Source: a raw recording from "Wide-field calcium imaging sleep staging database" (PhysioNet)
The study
A collection of live widefield GCaMP recordings from 12 mice, acquired at 16.81 Hz and scored by the authors in 10 s epochs as wake, NREM sleep, REM sleep or artefact. It pairs cortical calcium images with sleep-state labels.

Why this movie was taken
It is one minute of one recording among many, not chosen for what it shows, so it may be uneventful. The excerpt was picked to hold a change of state if there was one; the authors scored all six epochs as awake. The view is the whole dorsal cortex of mouse Ms12, front apparently up. GCaMP reports calcium; single cells are not resolved. Mid-grey is baseline, white +2.9%, black -2.9%; outside the brain is also black. Contrast is fixed for the whole movie. There are 504 frames from 0 to 60 s (about 0.12 s apart), each the mean of 2, enlarged 4-fold. No scale or stimulus is recorded. The whole-brain mean appears to have been removed, so shared slow waves are hidden and regions can look opposed through processing alone.

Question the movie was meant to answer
How does the calcium signal vary across the dorsal cortex and over time during this minute, and does any pattern relate to the scored state?

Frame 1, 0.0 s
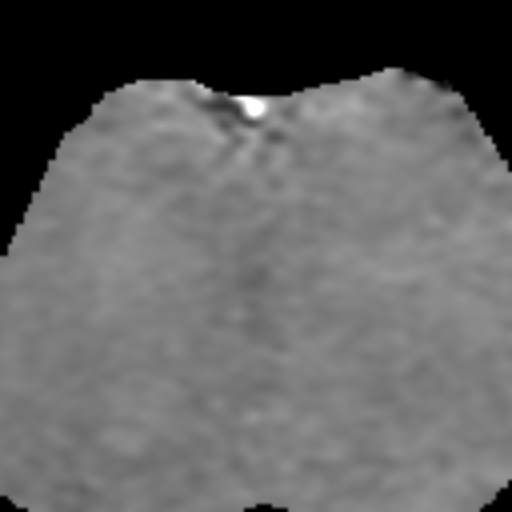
The dorsal cortex of mouse Ms12 is viewed from above, probably with frontal motor areas leading, somatosensory cortex at the sides, retrosplenial cortex along the midline and visual cortex at the back. When neurons fire, calcium enters and GCaMP fluoresces more, so each point reports the pooled activity of many cell bodies, dendrites and axons. Callosal and thalamic connections normally make matching areas of the two hemispheres rise and fall together. In other work, wakefulness gives local, shifting patterns tied to movement and sensation, while NREM sleep gives large slow waves as neurons alternate between firing and silence. The recording asks whether such patterns track the scored state, here awake throughout.

At this moment most of the cortex sits near baseline, with only faint mottling and no clear area or hemisphere active, as desynchronised waking activity could give. Removal of the whole-brain mean would, however, also hide a shared rise or fall. The midline is slightly darker, perhaps because the sagittal sinus overlies it. The one strong signal is a small spot at the front midline, flanked by dark streaks. Its sharp edges, unpaired position and opposite-signed border suggest vessel or tissue movement near the frontal venous sinus rather than neuronal firing, though one frame cannot settle this.

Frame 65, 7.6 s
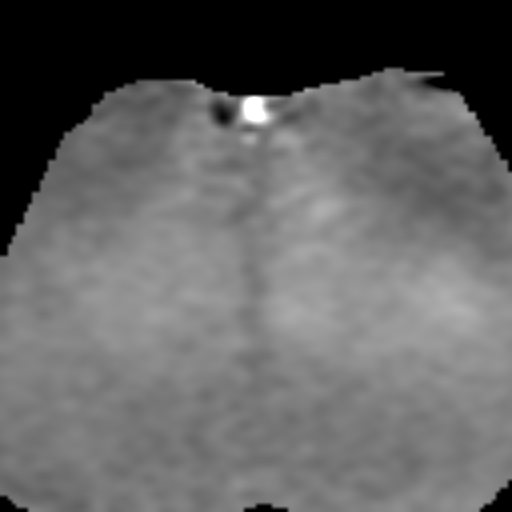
Broad cortical areas now change together in both hemispheres, most likely because sensorimotor networks are being recruited in short bouts as the awake mouse moves or receives touch. Near 1.3 s the central, probably limb and trunk somatosensory, cortex rises faintly on both sides. The anterolateral cortex, probably motor and face areas, then rises on both sides twice, by about 0.6% at 3.8 s and 0.5% at 5.2-5.6 s, each time for roughly half a second and with an almost even cortex between. A weak lateral patch remains in the right hemisphere near 6 s. At 7.6 s the pattern has reversed: central cortex is raised on both sides, and the anterolateral cortex is low. Callosal and shared thalamic input could produce this pairing. With the mean removed, the low areas may simply be rising less, so inhibition cannot be inferred; blood-volume changes could also contribute.

The frontal midline spot changes sign about three times a second and does not follow these areas, which strengthens the vessel or tissue movement reading.

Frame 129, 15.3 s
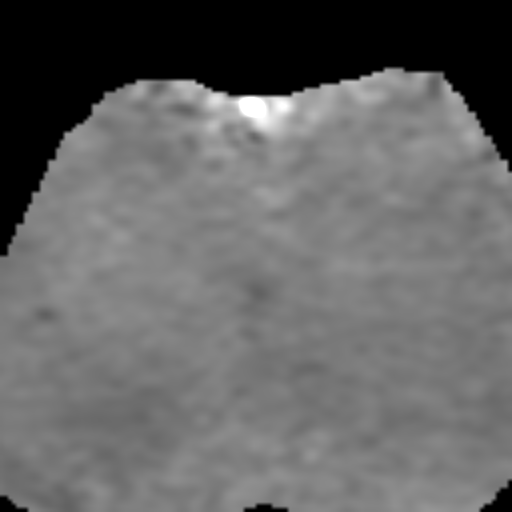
The limb and trunk sensorimotor networks are recruited again before the cortex becomes even, probably because movement or touch comes in bouts. The contrast of 7.6 s weakens by 8.9 s, leaving the right lateral cortex raised. At 11.5 s posterior cortex, probably parietal and visual, is low on both sides, while the left frontal-to-central cortex and the posterior midline, perhaps retrosplenial, are slightly higher. Near 13.6 s central cortex rises on both sides to about 0.5%, as much as at 7.6 s and for about half a second, with right anterolateral cortex low. The differences are mostly gone by 15.3 s. The return of nearly the same paired pattern suggests a recurring network state driven by shared callosal or thalamic input. Brief, changing patterns fit the scored wakefulness, but removing the mean would hide shared slow waves, so they cannot exclude NREM sleep.

The frontal midline spot keeps flipping sign, about three times a second, still independent of these bouts. A small dark point in left lateral cortex stays in place from 11.5 s, so it is probably a vessel absorbing light.

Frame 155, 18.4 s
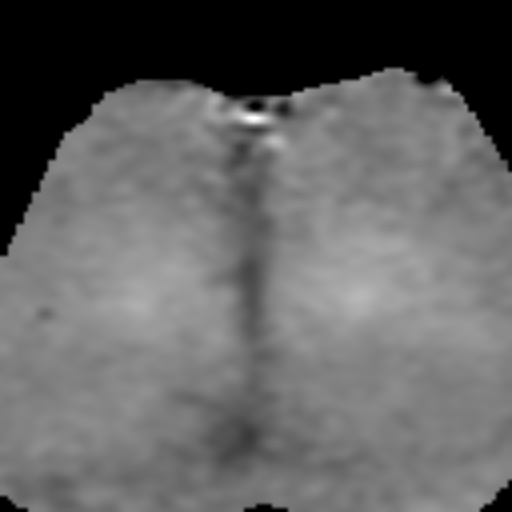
The central cortex, probably limb and trunk somatosensory, becomes active again on both sides, while the midline darkens along the likely course of the superior sagittal sinus. The paired rise is faint and more anterior at 16.3 s, especially on the right, then stays near 0.5% from 17.5 s, peaks near 0.7% at 18.4 s and is centred farther back, consistent with renewed movement or touch.

The midline streak is not new, since a weaker one accompanied the bouts at 7.6 and 13.6 s. It deepens slowly to about -0.6% by 17.7 s, then within roughly 0.1 s jumps to -0.9%, with a vessel-like branch and a posterior patch at -1.1%, just as central cortex peaks. Blood filling is too slow for that jump. The sinus contains no GCaMP neurons, so subtracting a shared cortical rise would make it look negative at once; this is now the simpler reading. Blood may still add to the slow part, and the posterior patch might include less active retrosplenial cortex.

The frontal spot keeps flipping sign and the right frontal edge also changes, supporting tissue movement.

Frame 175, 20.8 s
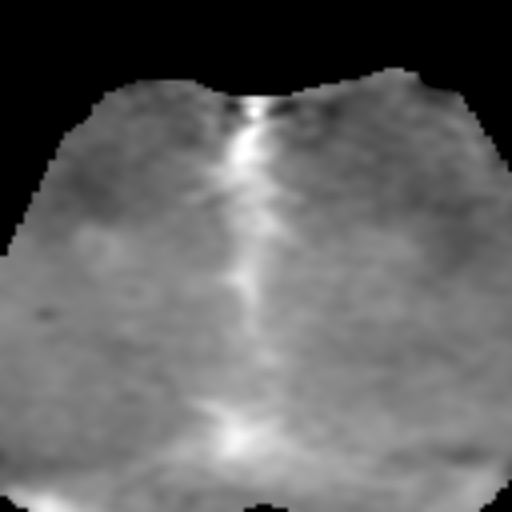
The paired central, probably somatosensory, activity peaks again at about 19.1 s and then fades, and the midline band weakens with it until the cortex is almost even at 20.4 s. This parallel decline fits a bout of movement or touch ending.

Between about 20.5 and 20.8 s the midline turns strongly positive along its length, from -0.4% to +1.5%, together with side branches and the posterior patch, while frontal and anterolateral cortex, probably motor areas, falls by about 1% on both sides. Blood flow usually changes over a second or more, so slow blood filling cannot explain this step. A sudden cortex-wide fall in GCaMP signal, deepest in frontal areas, could leave the non-neuronal sinus and veins looking bright after mean removal. A movement displacing tissue or compressing vessels could also do this, and active retrosplenial or medial frontal neurons may contribute. This abrupt event alone does not indicate sleep.

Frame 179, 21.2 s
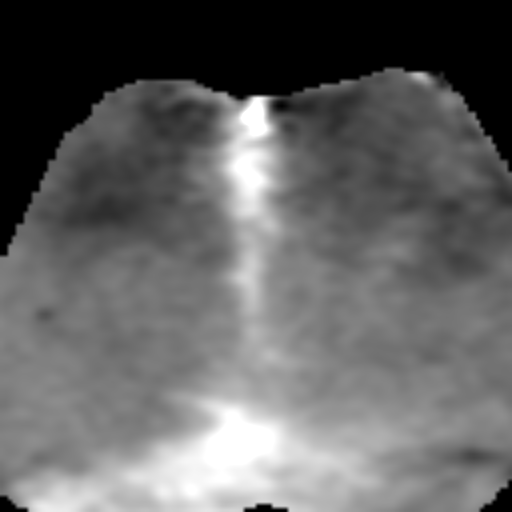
The venous sinuses and overlying tissue probably shift or are squeezed in quick pulses, perhaps as the awake mouse moves or breathes hard. The midline signal holds until 20.9 s, weakens by 21.0 s and is almost gone at 21.1 s, then returns stronger about 0.1 s later. It now widens posteriorly into a wedge along the back edge, reaching farther on the left, as might be expected where the sagittal sinus meets the transverse sinuses. Blood-flow responses are too slow for this flicker. GCaMP usually decays over a few hundred milliseconds or longer, so the earlier idea of a sudden cortex-wide calcium fall also becomes less likely, though retrosplenial or visual neurons may still contribute.

While the midline fades, central, probably somatosensory, cortex is faintly raised on both sides. That contrast weakens when the midline surges, and frontal and anterolateral cortex look lower; mean removal may cause part of this, so it need not mean motor neurons stopped firing.

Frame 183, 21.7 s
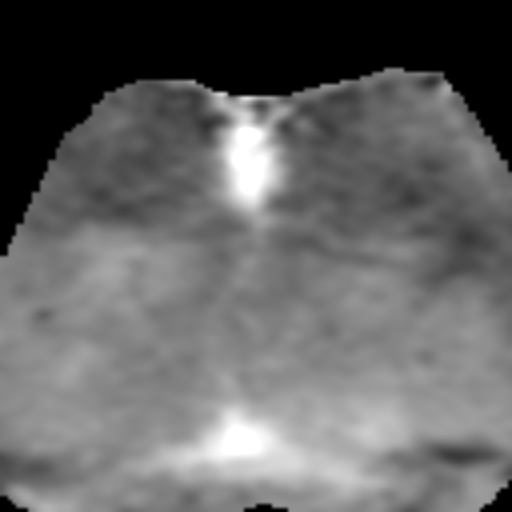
The central, probably limb and trunk somatosensory, cortex returns to its earlier level as the midline event breaks up, so its contrast comes mainly from the frontal and anterolateral cortex staying low. Central cortex recovers from about -0.3% to +0.25% on both sides by 21.4 s, no higher than its average before the event, and by 21.7 s it holds better on the left than on the right. The front remains about 0.9% below baseline, with a fairly sharp border. Recovery within 0.2 s fits renewed firing or the passing of a brief artefact, and mean removal may exaggerate the frontal contrast.

The midline no longer changes as one structure: its middle stretch fades by 21.6 s, while a frontal segment stays strong and the posterior wedge shrinks without disappearing. My earlier idea of the whole sinus pulsing together is therefore incomplete; the lasting frontal segment might include medial frontal neurons or a longer-lived tissue displacement. Dark streaks along the posterior edge on both sides, stronger on the right, probably mark shifting transverse sinuses or their borders. The frontal tip still changes shape between frames, so movement continues.

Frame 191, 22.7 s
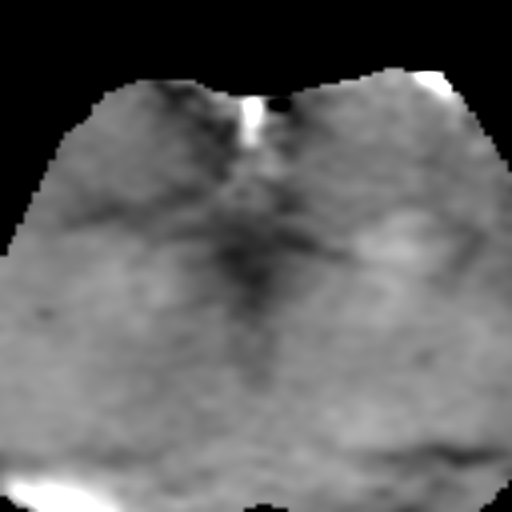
The midline event weakens, returns and then partly reverses. The frontal segment and posterior wedge dip together near 22.0 s, regain full strength about 0.1 s later, then shrink together from 22.3 s, leaving only the frontal tip by 22.7 s. Their shared dips suggest one common cause, probably tissue or sinus moving in pulses, although linked firing of medial frontal and retrosplenial neurons could look similar.

Just behind the frontal segment, the midline falls below baseline from about 21.8 s and darkens into a tapering band, with thin, vein-like side branches by 22.7 s. Blood filling the sinus and its veins could do this, since flow commonly rises a second or so after neurons fire; displacement or less active medial cortex remains possible.

Frontal and anterolateral cortex returns toward the level of central cortex, so the contrast fades, leaving a small raised patch in the right hemisphere, perhaps forelimb or neighbouring motor cortex. Strong signals at the left posterior and right frontal edges are unpaired, so movement probably continues.

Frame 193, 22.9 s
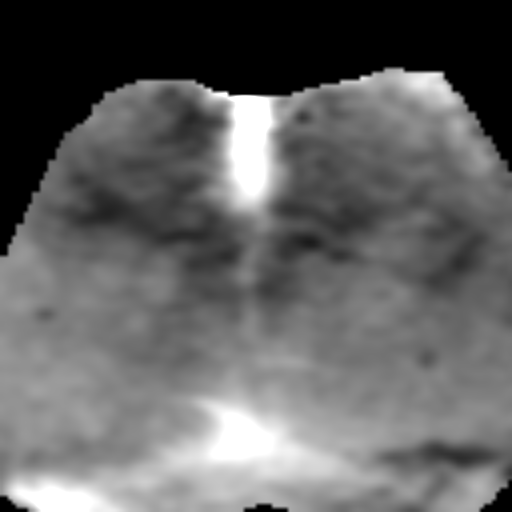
The midline event starts again, so its decline at 22.7 s was a pause between pulses rather than an end. The frontal segment and the posterior wedge, near the likely junction of the sagittal and transverse sinuses, rise together by 22.8 s and strengthen by 22.9 s. This repeated pairing of front and back favours a shared mechanical cause; in other work, detectable but small brain movement occurs when head-fixed mice start to run (PMC12119086). Linked medial frontal and retrosplenial firing could also rise this fast, so it remains possible.

Between them, a thin brighter line now splits the dark midline band, though the band as a whole stays below baseline, as do the flanks and vein-like side branches. It lightens from about -1.6% to -0.4% within 0.25 s, too fast for slow blood filling alone, although the band and branches may still hold extra blood.

Central cortex drops by about 0.7% on both sides in the same 0.1 s, and frontal and anterolateral cortex becomes lower too. So wide a fall as the midline rises suggests mean removal, or a loss of light across the cortex, more than firing changes in any one area.

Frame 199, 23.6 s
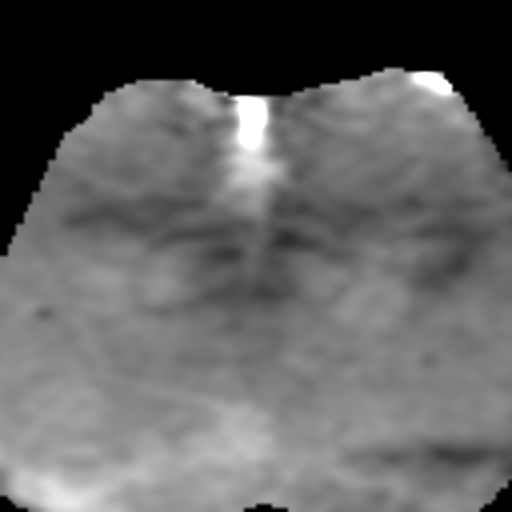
The midline surge now decays without another rise, probably because the displaced tissue and sinuses are settling after the movement. The posterior wedge shrinks steadily from 22.9 s to a faint haze by 23.6 s, while the frontal segment retreats toward its tip. Rising within about 0.2 s but fading over some 0.7 s also suits GCaMP in retrosplenial and medial frontal neurons, so this decay weakens the case for a purely mechanical cause. The left posterior edge holds until 23.5 s and then drops, while the right frontal edge stays strong, so the edges do not settle together.

The curved, vein-like dark branches between frontal and central cortex outlast the pulse, having persisted since about 22.7 s. Their persistence favours extra blood absorbing light, although a lasting tissue shift remains possible. Frontal, anterolateral and central cortex all move back toward baseline by 23.6 s as the midline signal falls, as expected if mean removal had deepened their apparent drop.

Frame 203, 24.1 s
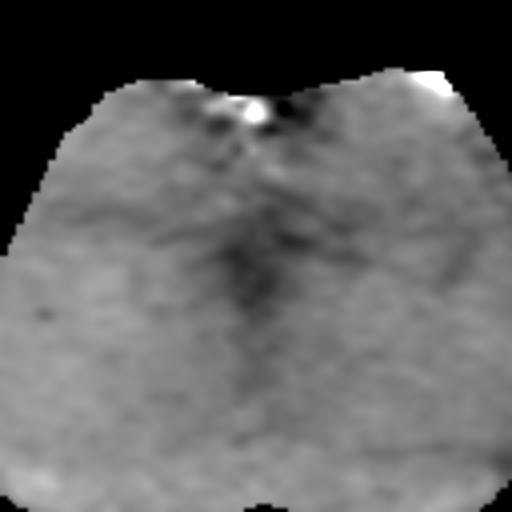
The midline surge ends, leaving medial cortex low, probably because blood has increased there after the earlier activity. The frontal segment retreats to its tip by 24.1 s, and the thin positive line through the midline is gone by 23.7 s. A dark patch then deepens until about 24.0 s and extends faintly backward along the midline by 24.1 s. It occupies the site that darkened before this surge and has stayed about 1% below baseline since 22.4 s, so the surge masked only part of a slower fall. The patch is wider than the sinus alone, suggesting absorption by blood in medial motor or neighbouring cortex as well, although reduced firing there or settling tissue could look similar.

The vein-like branches weaken on the left but persist on the right, so any extra blood is not clearing evenly. A strong negative spot forms just right of the frontal tip by 24.0 s; this opposite-signed pair fits a sideways tissue or vessel shift. Most lateral cortex becomes more even, with no sign of a new sensorimotor volley.

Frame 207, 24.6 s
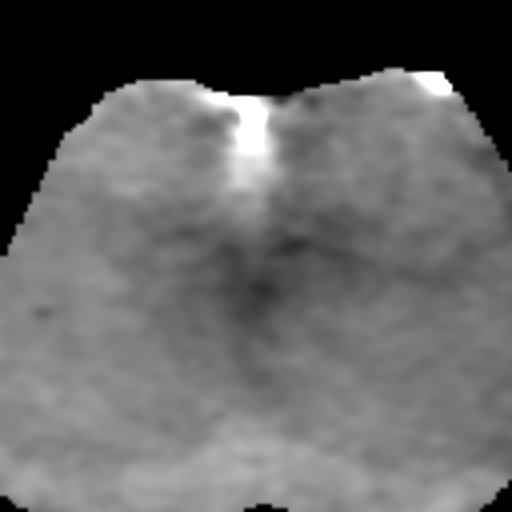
A weaker frontal-posterior midline event begins, but it builds in steps and leaves the dark medial patch in place, so the two probably have different causes. The frontal segment extends backward from its tip by 24.2 s, changes shape with little further growth until 24.5 s, then strengthens and lengthens by 24.6 s. The posterior midline rises faintly by 24.2 s and is a broad, soft-edged wedge by 24.6 s, at only about a quarter of its earlier strength. With the dark streaks along the posterior edge now faded, this wedge looks less like a shifting sinus and could include retrosplenial and medial visual firing. The frontal segment's sharp sides and changing outline still suggest tissue movement, perhaps alongside medial frontal activity.

The medial patch softens and spreads sideways, and the right vein-like branch persists while the left fades. Their survival through the new rise favours lingering extra blood, though reduced medial motor firing remains possible. Lateral cortex shows no clear paired sensorimotor volley.

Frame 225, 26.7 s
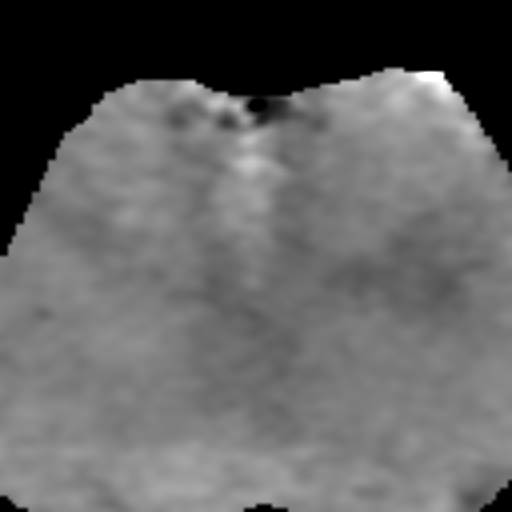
The midline event dies away in two separable parts, probably tissue or vessel movement at the frontal tip and a slower signal in medial frontal cortex. The segment narrows and weakens over about 1.5 s, longer than the decay of the strong surges. Between 26.4 and 26.7 s its tip, almost always positive since the event began, flips to strongly negative, while a soft medial haze remains behind it. A flip this abrupt fits displacement; the haze could be medial motor neurons with fading GCaMP calcium, or tissue still settling. The posterior wedge flattens into a faint band.

The low area leaves the midline. By 25.3 s it is broad but stronger on the right, by 25.6 s a patch in right central cortex, probably limb sensorimotor, and by 26.7 s it lies farther lateral, while medial cortex recovers. Left central cortex is low as well, about 0.5% below its level before the event against about 1% on the right, so both hemispheres are affected unequally. The right branch dissolves into this patch, so a fixed blood-filled vein no longer explains it well. A delayed, uneven rise of blood in recently active limb cortex, or reduced firing there, is likelier.

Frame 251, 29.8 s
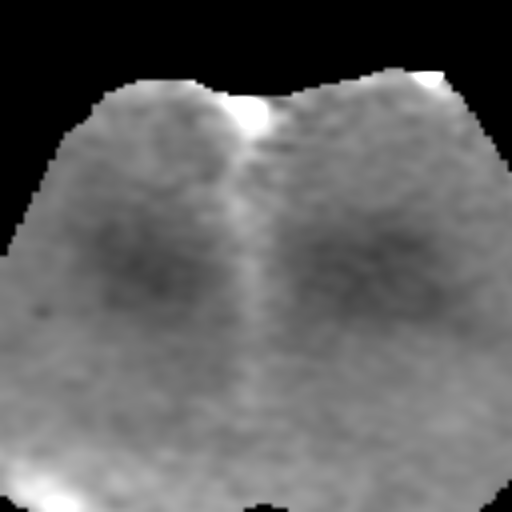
The limb and trunk sensorimotor cortex sinks slowly on both sides, probably as a delayed after-effect of the midline event rather than a fresh pause in firing. Both sides had already dropped together near 22.8 s; the left partly recovered, falls again by 27.8 s, and both reach about -1.1% by 29.8 s after a brief softening at 28.4-28.7 s. In other mice, running raises blood volume in forelimb and hindlimb cortex but not in frontal cortex (PMC6893036), and absorption by extra blood lowers raw GCaMP signal (PMC5648115). That would fit the place and pace, although labs often correct for absorption and none is recorded here. Lower neuronal firing could look the same, and mean removal may exaggerate the drop. The anterolateral cortex, probably motor and face areas, rises briefly on both sides at 28.0-28.3 s, a faster change more like firing.

The medial frontal signal collapses by 28.3 s and then partly returns. A narrow line extends along the sinus by 29.3 s as central cortex deepens; the opposite signs recall 18.4 s, so mean removal around a vessel without GCaMP neurons is plausible. The frontal tip flips repeatedly and the left posterior edge brightens alone, favouring continuing tissue movement.

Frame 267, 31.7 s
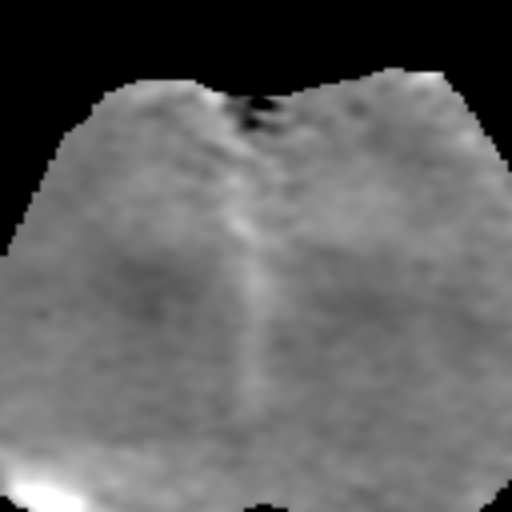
The limb and trunk sensorimotor cortex stays in its slow paired low, with small fast changes riding on it. The low is deepest near 29.9-30.2 s, eases at 30.9-31.1 s and is shallower by 31.7 s, more on the right than on the left, but both sides remain well below their earlier level. The two sides waver together within about 0.3 s, too fast for blood volume alone, so shared thalamic or callosal drive probably supplies the fast part, while the seconds-long low could be blood or a lasting drop in firing. By 31.7 s the cortex just in front, probably forelimb or medial motor areas, rises faintly on both sides.

The midline line brightens as the central low eases, which weakens my idea that it simply mirrors central cortex; a slow fall of light-absorbing blood in the sinus could explain its growth. The frontal tip changes sign about three times a second while the left posterior edge stays high, so tissue or vessel movement there remains independent of the sensorimotor change.

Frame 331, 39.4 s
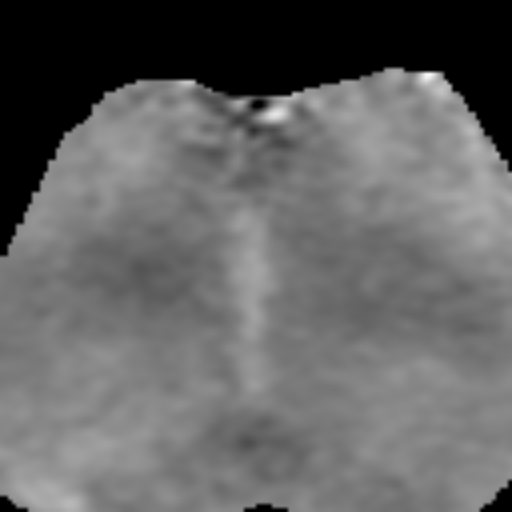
The limb and trunk sensorimotor cortex climbs slowly out of its paired low, from about -0.8% on both sides at 33 s to about -0.2% by 39 s. This steady recovery over several seconds looks more like blood volume returning to normal, or a slow change in excitability, than repeated drops in firing. Faster paired dips ride on it, such as the one at 39.4 s, when anterolateral cortex, probably motor and face areas, and posterolateral cortex are slightly higher; these probably reflect shared thalamic or callosal drive. The forelimb rise at 31.7 s does not grow into a volley. Mean removal may exaggerate the opposed levels.

The midline line keeps brightening, to about 1%, while central cortex recovers, which favours a slow change in sinus blood over a mirror of neuronal activity. Its front part drifts through baseline near 37 s and is lost by 38.1 s, and behind it a soft dark patch deepens over the same seconds. The frontal and posterior midline therefore drift down together, perhaps through displacement settling or shared blood changes; quieter retrosplenial cortex may add to the patch. The left posterior edge fades, while the frontal tip keeps changing, consistent with continuing tissue movement.

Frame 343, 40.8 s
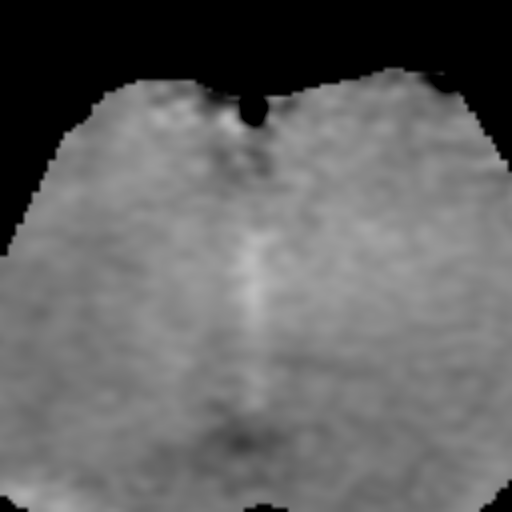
The limb and trunk sensorimotor cortex completes its slow recovery to baseline, and by 40.8 s may be starting a new recruitment, probably as shared thalamic or callosal drive rises. Only weak, uneven differences remain after 39.6 s, including a brief anterolateral rise near 39.7 s that lingers on the left at 40.1 s. Between 40.6 and 40.8 s, central and neighbouring frontal cortex rises by about 0.4% on both sides, more clearly on the right, while posterior cortex looks relatively low. This speed suits GCaMP reporting neuronal firing, but the rise is small and mean removal may contribute.

The midline line and the dark patch behind it persist through this change, with the patch more compact than before. Their independence from central cortex again favours slowly changing blood in or near the sinus, though quieter retrosplenial cortex could also explain the patch.

The frontal tip stays strongly negative from 40.1 s and enlarges, while the right frontal edge flips to negative, as expected from tissue or vessel movement rather than firing.

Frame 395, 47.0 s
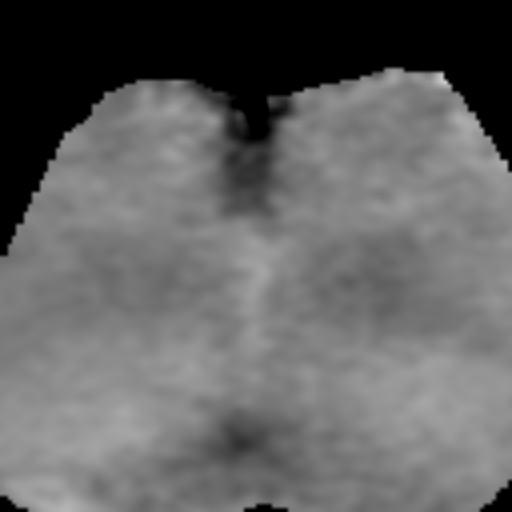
The limb and trunk sensorimotor cortex stays near baseline through most of this stretch, with only brief paired changes. The rise of 40.8 s is gone by 41.3 s, so it lasted about half a second. An unpaired rise in right lateral cortex, perhaps barrel or other somatosensory cortex, appears at 43.9 s. At 47.0 s central cortex dips by about 0.3% on both sides, more on the right, while parietal and visual cortex rises by about 0.4%; so fast a paired change fits shared thalamic or callosal drive, though mean removal may create part of the opposition.

The frontal midline sinks gradually, from about -0.5% at 41 s to about -1.2% by 47.0 s, with rapid wobble on top, along the same sharp-sided segment that was positive in the earlier surges. The posterior dark patch deepens over the same seconds, so front and back still drift together. This reversal over some 20 s favours slow displacement in the other direction or slowly changing blood; quieter medial frontal neurons could contribute. The midline line between them stays near 0.8-1% throughout, so it does not share their fall.

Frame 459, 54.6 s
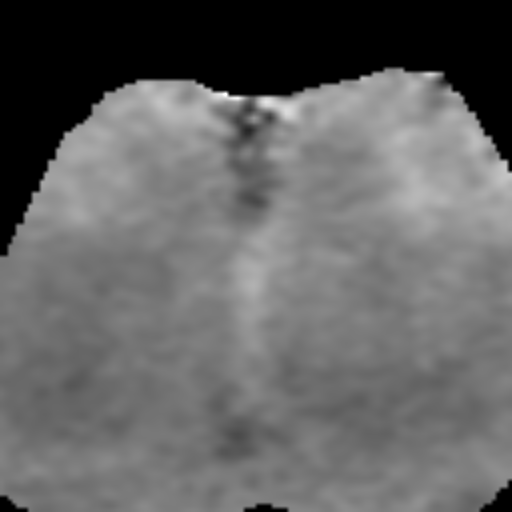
The anterolateral cortex, probably motor and face areas, is recruited in repeated short bouts on both sides, perhaps as the awake mouse whisks, licks or moves its forelimbs. It rises to about 0.5% at 48.1 s, falls to -0.4% at 48.9-49.4 s while parietal and neighbouring posterior cortex rises, climbs again at 51.7 and 53.7 s, and reaches 0.5% at 54.6 s as posterior cortex falls by 0.4%. This front-back seesaw may reflect alternation between motor and parietal or visual networks, but mean removal can create much of it. Central cortex stays near baseline, slightly lower on the left at 48.3 s, and the right lateral cortex, perhaps barrel or other somatosensory, rises slightly at 52.1-53.3 s. The paired frontal rises fit shared callosal or thalamic drive.

The frontal midline segment and posterior dark patch both weaken by 50.8 s and return by 52.1 s, as expected from their shared slow drift; brain or sinus displacement, or shared blood changes, could link them. The frontal tip's shifting rings and stripes favour displacement there. The midline line stays near 0.7% on average, a little lower than before, so it outlasts these bouts.

